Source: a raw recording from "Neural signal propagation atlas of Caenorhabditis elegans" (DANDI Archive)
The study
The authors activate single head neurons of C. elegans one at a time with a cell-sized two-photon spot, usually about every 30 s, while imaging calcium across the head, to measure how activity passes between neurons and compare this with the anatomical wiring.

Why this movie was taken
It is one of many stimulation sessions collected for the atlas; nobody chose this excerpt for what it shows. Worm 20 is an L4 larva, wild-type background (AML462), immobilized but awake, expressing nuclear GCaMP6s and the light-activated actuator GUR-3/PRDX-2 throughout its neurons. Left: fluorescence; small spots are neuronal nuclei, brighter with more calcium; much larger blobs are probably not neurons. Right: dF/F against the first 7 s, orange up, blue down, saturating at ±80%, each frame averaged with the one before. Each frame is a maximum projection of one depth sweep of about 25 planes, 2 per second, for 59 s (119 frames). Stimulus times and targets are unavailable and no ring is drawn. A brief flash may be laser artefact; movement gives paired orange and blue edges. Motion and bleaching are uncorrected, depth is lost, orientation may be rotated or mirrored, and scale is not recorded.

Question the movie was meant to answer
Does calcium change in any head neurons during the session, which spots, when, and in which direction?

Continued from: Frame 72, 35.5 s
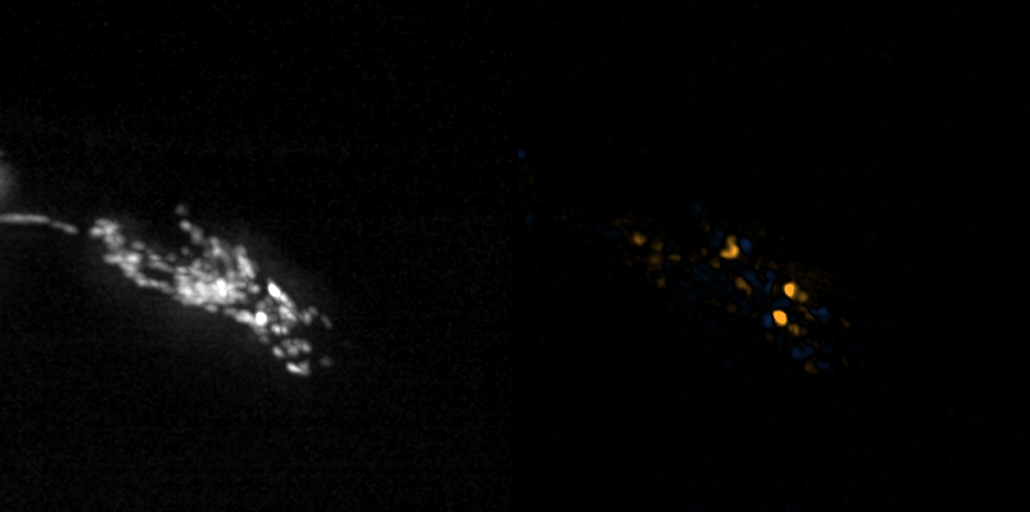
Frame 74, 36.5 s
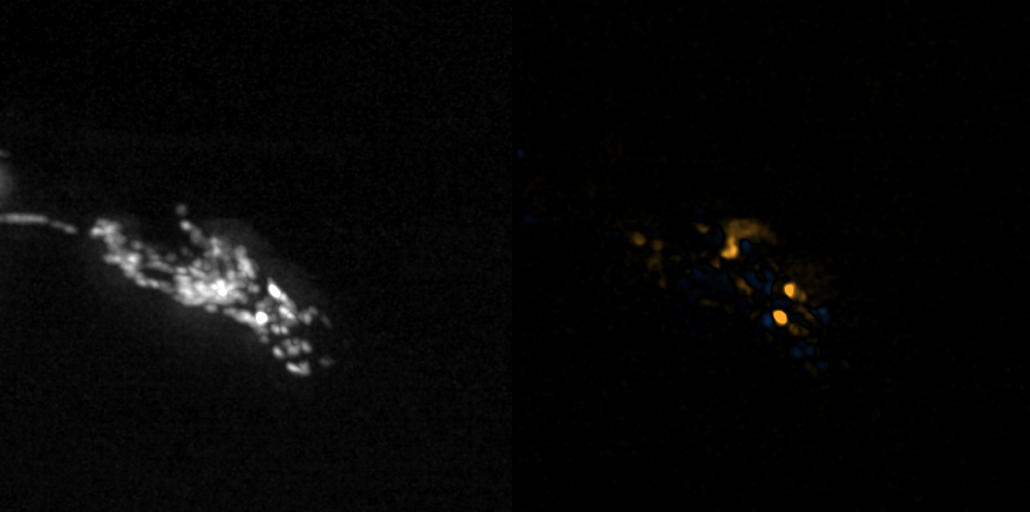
The animal is probably stimulated a second time, again close to the base of the projecting row. A broad, smooth glow appears just outside the ganglion there at 36.0 s, and at 36.5 s the empty field across the whole image brightens to about twice its usual level. The glow covers many nuclear widths and the nuclei barely move sideways, so neither a single neuron's calcium nor a whole-head shift explains it. The field brightened in the same way at 5.5 s, about 31 s earlier, which matches the usual spacing of pulses, and recorded pulses in other sessions do the same. A two-photon pulse aimed at or near the row-base cells is therefore likely, though not recorded.

The two neurons facing each other away from the strand are still active together. The round one stays at the dF/F display limit about 5.5 s after onset, and its partner stays close to it, both keeping their places and outlines.

The outer row-base nucleus looks brighter at 36.5 s, but the glow overlaps it, so that rise is not yet evidence of calcium. The faint dip along the core partly returns, still unresolved.

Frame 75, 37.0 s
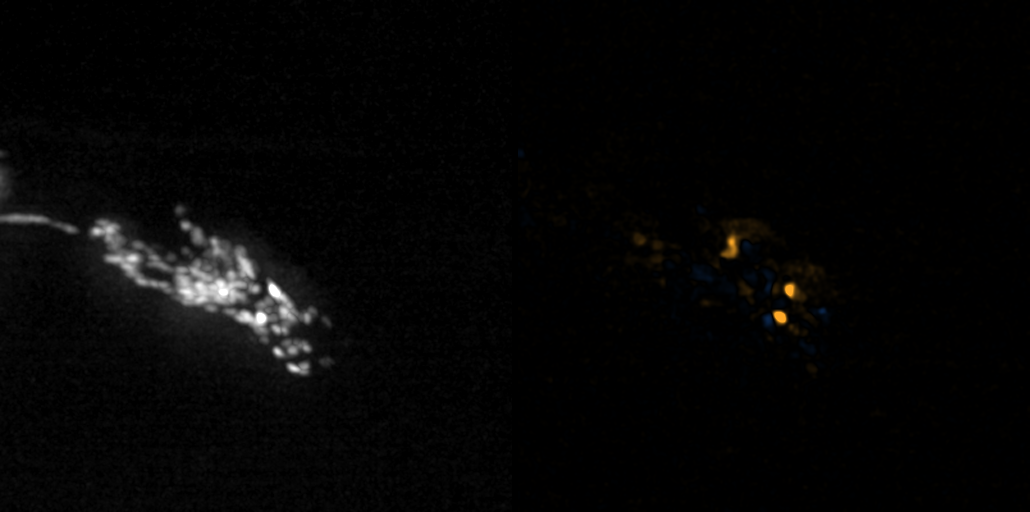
The stimulation light ends and the outer neuron at the row base is left brighter than before. The glow outside the ganglion is largely gone from the fluorescence by 37.0 s, after about a second, and its half-strength remnant in dF/F is what frame averaging would leave. GCaMP6s in a nucleus would fade more slowly, so this was scattered light, probably from a pulse.

The outer row-base nucleus reads about 110% above its early level at 37.0 s, against about 60% before the pulse, although the light itself is gone. That could be the first calcium of a direct GUR-3/PRDX-2 response, though a single frame is weak evidence. The inner neuron beside it continues its slow decline.

The two neurons facing each other away from the strand hold their calcium near the display limit, the round one about 6 s after onset. They rose about 5 s before this pulse, so it cannot have caused them. Faint rises beside them weaken, giving no support for recruited neighbours.

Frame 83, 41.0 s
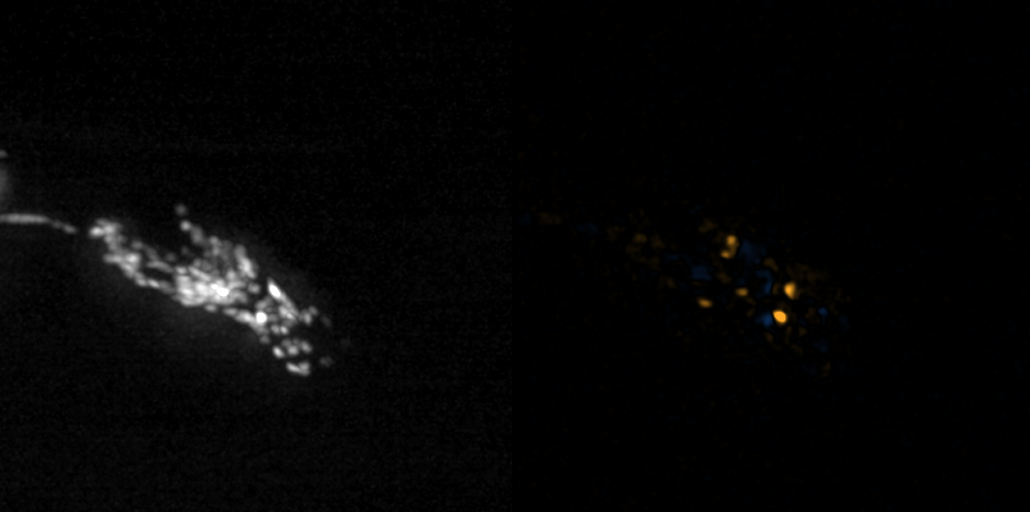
A fourth neuron slowly takes up calcium at the edge of the core opposite the projecting row. Its GCaMP6s signal climbs from baseline at about 36 s to roughly 60% above it by 41.0 s. It stays in place and keeps growing after a brief posture change at 39.5 s has scattered small rises elsewhere, so a graded depolarization is likely. The climb begins around the time of the probable pulse at 36-36.5 s, so a stimulus-driven or network response is plausible, but one trial cannot establish the link.

Two other cells change in the same seconds. The outer row-base neuron stays about 90-100% above its early level, clearly above its level before the pulse, while its inner neighbour fades below it. A nucleus between the row base and the core recovers from a dip and edges above baseline by 40 s, too weakly to call yet.

The facing neuron away from the strand may be starting to lose calcium, dropping slightly by 41.0 s; posture contributes. The round neuron stays near the display limit at about 10 s after onset.

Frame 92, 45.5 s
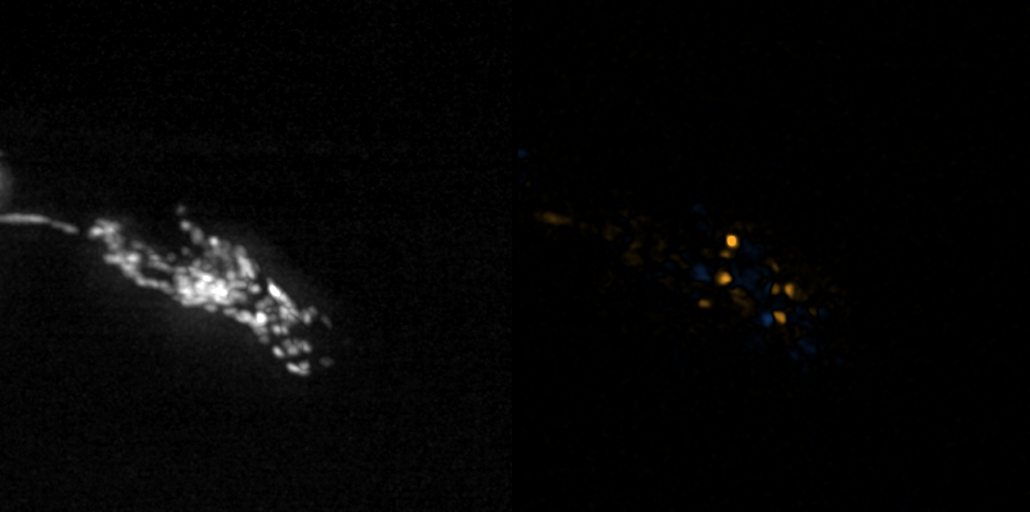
Two neurons between the row and the core now strongly take up calcium, some five to nine seconds after the probable second pulse. The outer row-base neuron climbs from about 90% to more than 200% above its early level between 41.5 and 45.5 s and becomes compact and saturated, while its inner neighbour fades to about 20-30% above. Their opposite courses at fixed positions show two cells. A fifth neuron, between this group and the core, steps up at 41.5 s and reaches about 75% above baseline by 45.5 s. Its signal stays in one place and the total light around it grows, which argues against simple displacement, although a dip beside it shows that overlap contributes.

Delayed recruitment by the stimulated cell, shared input or slow direct drive could explain these ramps; the movie cannot choose among them.

The fourth neuron levels off about 50-60% above baseline. The round neuron away from the strand begins to lose calcium about 13 s after onset and its partner continues a gentle decline, so their shared activity is ending. The strand-end nucleus has nearly returned to baseline, while the strand's faint rise varies, probably with posture.

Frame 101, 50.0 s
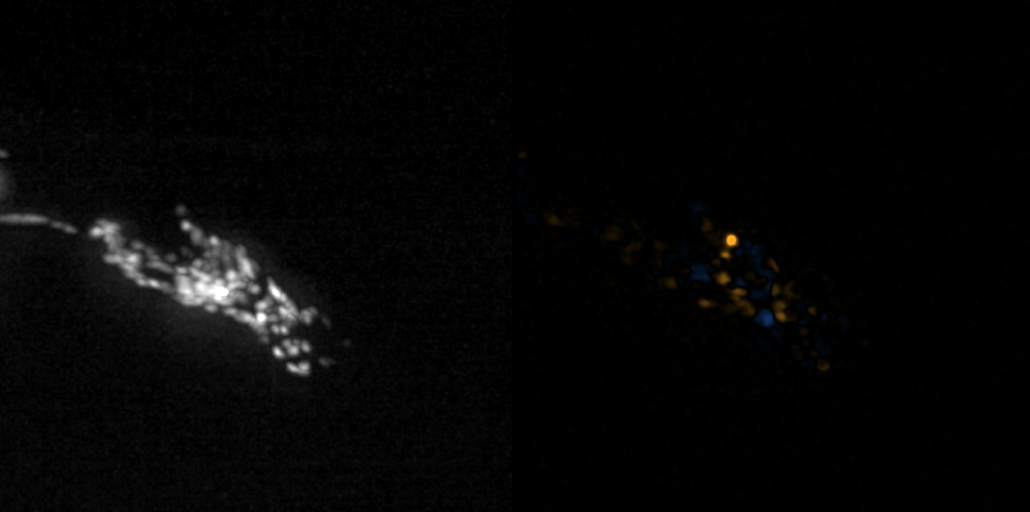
The round neuron away from the strand is losing its calcium in earnest. Its GCaMP6s signal still touches the display limit at 46.0 s, when posture favours it, then fades through 48.5 s to a weak dF/F remnant at 50.0 s, about 19 s after onset, a pace that fits nuclear calcium clearance. Its partner falls alongside, from about 45% to about 20% above its early level, so their joint activity is ending together.

The bright nucleus beside the round neuron goes on dimming, as it has since about 6 s, and is now about a third below its early level. A sideways shift would have moved both cells' edges together, and most other nuclei have kept their brightness, so general bleaching is unlikely. Falling calcium in that cell is possible, but slow drift in depth remains.

The outer row-base neuron stays saturated and compact, more than three times its early level, while the inner one is close to baseline. The strand-side lobe beside them keeps a weaker, separate rise, perhaps from a third cell. The fifth neuron stays about 70% above baseline, apart from a brief posture dip at 50.0 s, and the fourth declines slowly. Patchy rises along the core change shape every half-second, which favours displacement there.

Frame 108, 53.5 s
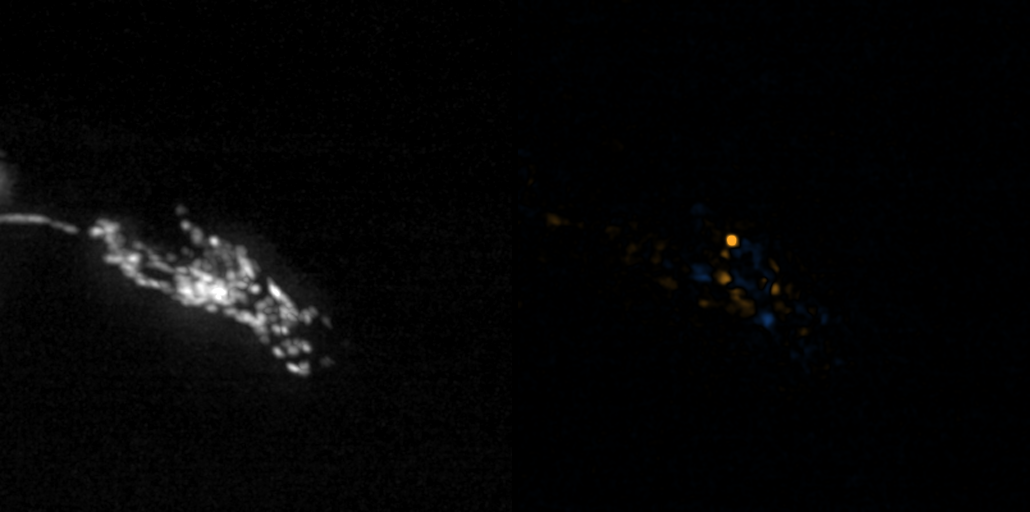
The round neuron away from the strand has now lost most of its calcium signal, closing an active episode of about 20 s, though not smoothly. Its nucleus is still bright through 50.5 s, dims sharply by 51.0 s and stays dim to 53.5 s. That half-second drop is too abrupt for nuclear GCaMP6s alone, so a posture change probably sharpened a decline already under way. The facing neuron is down to less than 20% above its early level, with no recovery.

The bright nucleus beside the round neuron stays about a third below its early level. Its fall has stopped deepening but has not reversed, so neither inhibition nor slow drift in depth is excluded.

The outer row-base neuron remains compact and saturated, about 17 s after the probable pulse near it, a sustained active state; its inner neighbour is back at its early level. The fifth neuron holds its calcium, peaking again about 80% above baseline at 51-52.5 s and easing slightly by 53.5 s. A fall alongside shows that posture affects its edge, but a rise held at one position for more than ten seconds is more likely real activation. No new neuron clearly responds.

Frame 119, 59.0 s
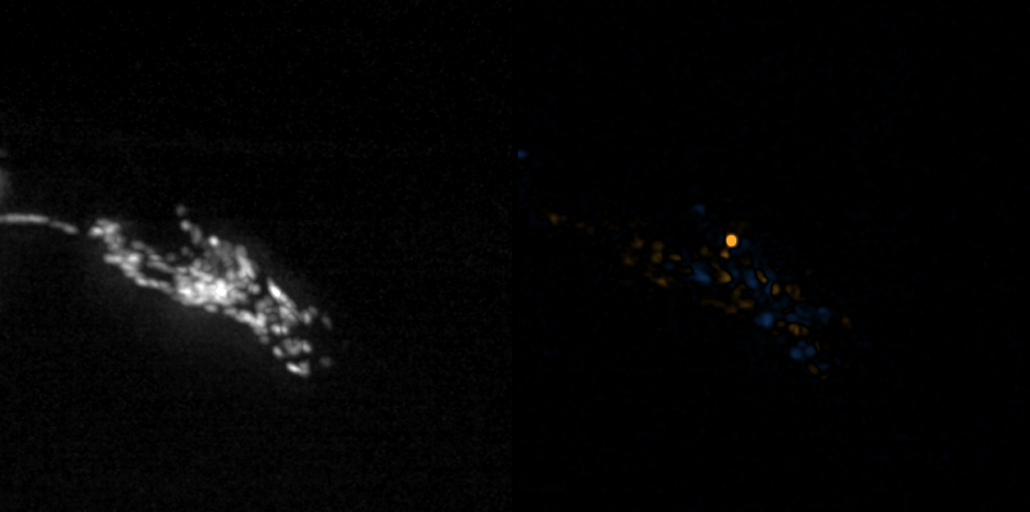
The outer neuron at the row base ends the session still strongly active, at roughly three and a half times its early GCaMP6s level. It holds through every posture change here, about 22 s after the probable second pulse, while its inner neighbour, active first, is now slightly below where it began. Continued calcium entry from a plateau-like depolarization is the likeliest cause; plateau potentials are reported in other C. elegans neurons such as RMD (PMC7704255). Whether the pulse started it remains uncertain without stimulus records.

The fifth neuron is slowly losing calcium, from about 50% above baseline at 54-57 s to about 35% at the end, and the fourth eases to about 20%. Gradual declines at fixed positions fit waning activity better than displacement, although each keeps a fall beside it or some patchiness.

The round neuron and its partner across the ganglion do not reactivate, so their joint episode looks finished. Small rises scatter along the whole ganglion at 54.5 s and mostly vanish by 55.5 s, and a new mix appears toward the end away from the strand at 59.0 s; both fit tissue displacement. The nucleus beside the round neuron stays about 30% below its early level throughout.

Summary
Head neurons of *C. elegans* often use graded potentials; depolarization admits calcium, which nuclear GCaMP6s reports over seconds. Although no stimulus record is available, the empty field brightened abruptly at about 5.5 s and again at 36-36.5 s, each time with extra light near the base of the projecting row. Recorded pulses in other sessions of this dataset brighten the field in the same way, so two pulses about 31 s apart, both aimed near the row base, are likely.

After the first, neurons at the row base took up calcium over about ten seconds, peaked near 16 s, and the main one declined slowly to its early level by about 50 s. At 31.0 s a round neuron away from the strand rose abruptly, and a neuron facing it followed within about half a second; both faded from about 41-43 s to near baseline by 51-54 s. After the second probable pulse, the outer row-base neuron climbed to more than three times its early level and stayed there, and two weaker neurons near the core rose and slowly declined. The head hardly moved sideways and the typical nucleus kept its brightness, so small depth changes, not bleaching, explain most weak, mixed changes.

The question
Yes: calcium very probably rises in at least six neurons.

- The inner row-base neuron rises from about 7-8 s, peaks near 16 s at about 2.6 times its early level, and fades to it by about 50 s. A lobe beside it on the strand side rises too but stays raised, perhaps a separate cell.
- Its outer neighbour is weakly raised from about 13 s, about double its early level after 37 s, saturates by 45 s and stays high at 59.0 s.
- The round neuron rises at 31.0 s and falls to a weak remnant by about 51-54 s.
- The facing neuron steps up at 31.5 s, reaches about 60% above its early level and declines from about 41 s.
- A fourth neuron, at the core edge opposite the row, rises from about 36 s to about 60% and declines slowly.
- A fifth, between the row base and the core, rises from about 38 s, reaches about 75% by 45 s and eases to about 35% by the end.

A small nucleus at the strand end probably also rises slowly, by about half between 16 and 32 s, and fades by 48 s. The clearest candidate for a fall is a bright nucleus beside the round neuron, which dims by about a third between 6 and 48 s and does not recover; slow drift in depth could also do this. Overlap, residual movement and missing stimulus records leave cell identities and causes unresolved.

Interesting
1. The two probable pulses fall near the row base and are followed by different neurons: the inner one after the first, the outer one, with the fourth and fifth, after the second. This could be direct drive of two adjacent targets with slow downstream recruitment, or spontaneous activity that happened to follow. I am fairly confident of the pulse times, moderately of two cells, and unsure of the connections. The laser log and repeated pulses on each cell, identified with NeuroPAL, would test it.

2. The round and facing neurons rise within about half a second of each other, some 25 s after the first pulse and 5 s before the second, and share a decline of similar length. They could be a bilateral pair or share input, acting spontaneously. Confidence is high for joint activity and low for coupling. Repeated recordings, before and after ablating one cell or in gap-junction or *unc-31* mutants, would help.

3. The nucleus beside the round neuron dims steadily while its neighbours keep their brightness. It could be a neuron active at the start and settling, or drifting out of the sampled depth. Confidence is low; a calcium-insensitive red nuclear reference would separate them.

